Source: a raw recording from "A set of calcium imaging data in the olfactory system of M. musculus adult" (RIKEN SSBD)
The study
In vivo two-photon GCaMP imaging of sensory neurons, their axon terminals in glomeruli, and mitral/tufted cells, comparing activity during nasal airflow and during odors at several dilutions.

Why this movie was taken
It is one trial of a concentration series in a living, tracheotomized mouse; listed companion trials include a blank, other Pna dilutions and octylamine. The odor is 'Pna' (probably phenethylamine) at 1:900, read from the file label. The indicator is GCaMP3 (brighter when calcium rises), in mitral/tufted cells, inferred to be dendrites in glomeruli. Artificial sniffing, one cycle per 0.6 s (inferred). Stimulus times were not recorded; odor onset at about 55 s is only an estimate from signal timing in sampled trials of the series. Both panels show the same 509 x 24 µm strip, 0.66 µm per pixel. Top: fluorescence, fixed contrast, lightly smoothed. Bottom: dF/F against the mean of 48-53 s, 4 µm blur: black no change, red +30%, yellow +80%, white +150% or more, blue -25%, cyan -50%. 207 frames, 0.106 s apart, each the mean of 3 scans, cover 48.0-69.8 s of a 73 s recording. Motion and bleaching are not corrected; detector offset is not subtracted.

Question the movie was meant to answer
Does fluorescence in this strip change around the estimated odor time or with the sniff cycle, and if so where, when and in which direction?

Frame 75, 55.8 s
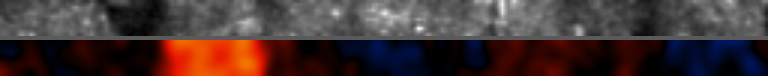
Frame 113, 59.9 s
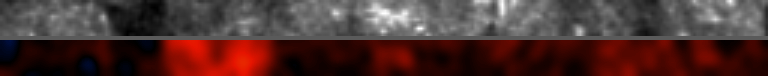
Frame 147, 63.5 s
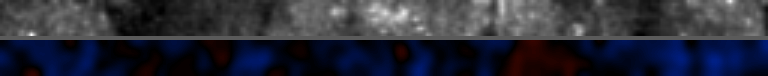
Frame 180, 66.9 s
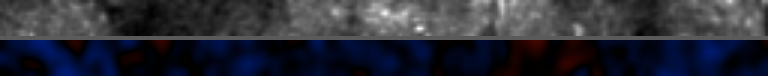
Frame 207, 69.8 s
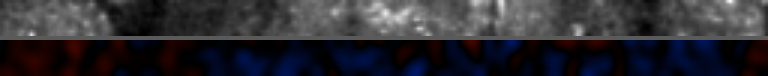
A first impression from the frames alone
Output dendrites that respond moderately during the odor fire most strongly as it ends. GCaMP3 in this zone pulses only to about +20% during the odor. It then jumps to about +40% at 61.4 s and +26% one sniff later, while the strong glomerulus collapses to baseline. The zone was raised during the odor rather than held below baseline, so simple rebound from net suppression is not enough. Excitation and inhibition could have been nearly balanced, with inhibition ending first. Alternatively, the input could prefer a falling or lower concentration, for example through relief of receptor antagonism or saturation. According to the notes, it recurs at the two other dilutions, is smaller with octylamine and is absent from the blank. Sniff-locked off-responses this selective are worth following because they would mark the end of an odor with a different glomerulus.

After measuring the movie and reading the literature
A glomerulus that fires hardest as odor ends
In one mouse olfactory bulb, one patch of output-cell dendrites showed no excitation on the first sniff of an odor, responded weakly while it lasted, and gave its largest response on the sniff when the odor ended, in 3 of 3 trials at three dilutions, more weakly for a second odor and not for a blank; the cause was not tested.

The tests that would decide the cause could not be run: no odor-duration change, sensory-terminal imaging, drug or odor sensor exists in these files. The observation itself holds. In 3 of 3 Pna trials, in one mouse, two adjoining parts of a zone of mitral/tufted dendrites give their largest response on the sniff when the odor ends. At 1:900 the last patch averages 0.14 per odor sniff (maximum 0.20), then reaches 0.39 at 61.44 s and 0.26 one sniff later, while the strong glomerulus falls to baseline. The offset sniff is 1.4-2.0 times the largest odor sniff. The second offset sniff beats that maximum in only 1 of 3 trials, and only in the last patch. Octylamine gives a weak burst in the last patch alone (0.17 against 0.11); the blank gives none.

Scan averaging, blur and my spatial averaging could not create this: every display row and column of the zone agrees, against 2-6% of columns elsewhere, and sideways drift is negligible.

The first odor sniff is informative but weaker than it first looked. The last patch shows no excitation in 3 of 3 Pna trials (-0.01 to 0.02) while the strong glomerulus is already at 0.30-0.32. The peak is at the low end of the preceding 12 sniffs, but by only a few hundredths, and the near side does not share it consistently; octylamine excites that side at once. So the contrast between entering and leaving sniffs is seen, whereas early inhibition is only hinted at, and delayed excitation would serve as well. The strong glomerulus is saturated over nine-fold dilution and cannot stand in for concentration.

My preferred account, inferred and held at 45%, is that odor-driven inhibition restrains this zone and ends before the excitation does. A sensory-input origin is at 30%, partly because the near side is larger at the weakest dilution, in one trial. A flow step specific to the odor line is less likely, since other airflow-sensitive patches do not burst, but the blank's onset pulse and lasting drop in this same patch count against dismissing it. Locking to odor end rather than elapsed time is inferred.

Offset responses are known. The nearest paper I opened, PMC13066794, shows them in mouse mitral/tufted glomerular dendrites and proposes released inhibition; PMC3578271 counted OFF responses in 2% of glomerular regions. What is left is the sniff-by-sniff order (no first-sniff excitation, modest response, largest at the end) across three dilutions. The source paper could not be read and may plot it. A clean new example of a known kind.

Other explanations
1. Already present in the sensory input (relief of antagonism, desensitisation or saturation, sensory off-response): about 30%. For: near side is larger at 1:2700 (0.16 during odor against 0.12; burst 0.49 against 0.29-0.37), from one trial. Against: burst timing relative to the sniff does not get later at higher concentration, which matters only if the labels reflect nasal concentration. Needs terminal imaging; not possible here.

2. Plain tuning to a low concentration crossed during washout: about 13%. For: same dilution trend. Against: steady response at 1:2700 stays small (0.18 and 0.22 against bursts of 0.43 and 0.49) and the rising edge gives no burst. Lower steady concentrations were not tested, and the rise may be too fast.

3. Valve or airflow surge: about 8%. Against: none in the blank; two other patches with equally strong airflow pulses do not surge at Pna offset (0.06-0.09 and 0.07-0.14). For: the blank is not neutral in this very patch. Its onset pulse is 0.11, with amplitude 0.20 against a preceding range of 0.06-0.14, followed by a lasting drop to about -0.06. This patch is therefore sensitive to something about switching, and a flow step specific to the odor line is not excluded.

4. Motion, focus, display or noise: about 4%. Against: no lateral shift, zone-restricted, 3 of 3 repeats.

5. Locking to elapsed time since onset rather than to odor end: not separable, as odor duration never varies. The coincidence with collapse of the strong glomerulus makes odor end more plausible.

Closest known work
Nearest opened: PMC13066794 (long passages, not whole). Mitral/tufted dendrites in mouse glomeruli, GCaMP6f, awake; distinct glomerular sets respond during and after 5 s odors, ON and OFF patterns anticorrelated, release of odor-evoked inhibition proposed, rebound after suppression mentioned. Same: offset responses in M/T glomerular dendrites and the proposed mechanism. Left as new: in the passages read, no single-sniff resolution, no dilution series (the authors say concentration remains to be tested), and no example of a glomerulus excited during odor but more on the offset sniff.

PMC3578271 (opened): mouse juxtaglomerular cells; OFF in 3% of responding cells and 2% of 91 glomerular regions, verified with varied duration; rebound in 4 of 7 inhibited cells. Differs: mainly interneuron cell bodies, not sniff-resolved M/T dendrites.

PMC6397952 (opened): M/T spikes report concentration change per sniff, with history dependence. Differs: 46 of 49 such responses followed the sign of the step, so decreases mostly lowered firing; concentration steps rather than odor removal in the passages read.

PMC11908152 (opened, a check, keyword search): non-monotonic M/T glomeruli; no offset passage found. PMC8059884 (opened, a check, keyword search): diverse glutamate dynamics on M/T dendrites; no offset burst found. PMC7335155 (opened): no match for offset or rebound. PMC8127944 (opened, a check, keyword search): its tracking analysis avoids onset and offset.

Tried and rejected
- Gray-panel dF/F for amplitudes: inflated about 2.9-fold by a subtracted black level; used only as a check on ordering.
- Projection or averaging: each frame is the mean of 3 scans and the dF/F panel has a 4 µm blur. Both can only smooth; neither makes a burst of several frames about 100 µm wide in one zone. My averaging over rows and columns hides nothing, since all 12 rows and every column agree in the Pna trials. The common 48-53 s baseline could shift levels by the size of the slow drift (about 0.06), not by 0.2-0.3. The excerpt (48-69.8 s) covers baseline and recovery.
- Drift, duplicate frames, saturation: too small.
- General airflow surge: other flow-locked patches do not burst.
- Later burst at higher concentration: not seen; peaks at 61.42, 61.40 and 61.48 s for 1:300, 1:900, 1:2700, the difference following sniff phase.
- My earlier stronger claim that the first odor sniff suppresses the ordinary pulse: narrowed after a check to 'no excitation in the last patch'; the dip is small and the near side does not share it consistently.
- The one strong in-strip glomerulus as the source of inhibition: not shown; octylamine drives other patches and still gives a weak last-patch burst.

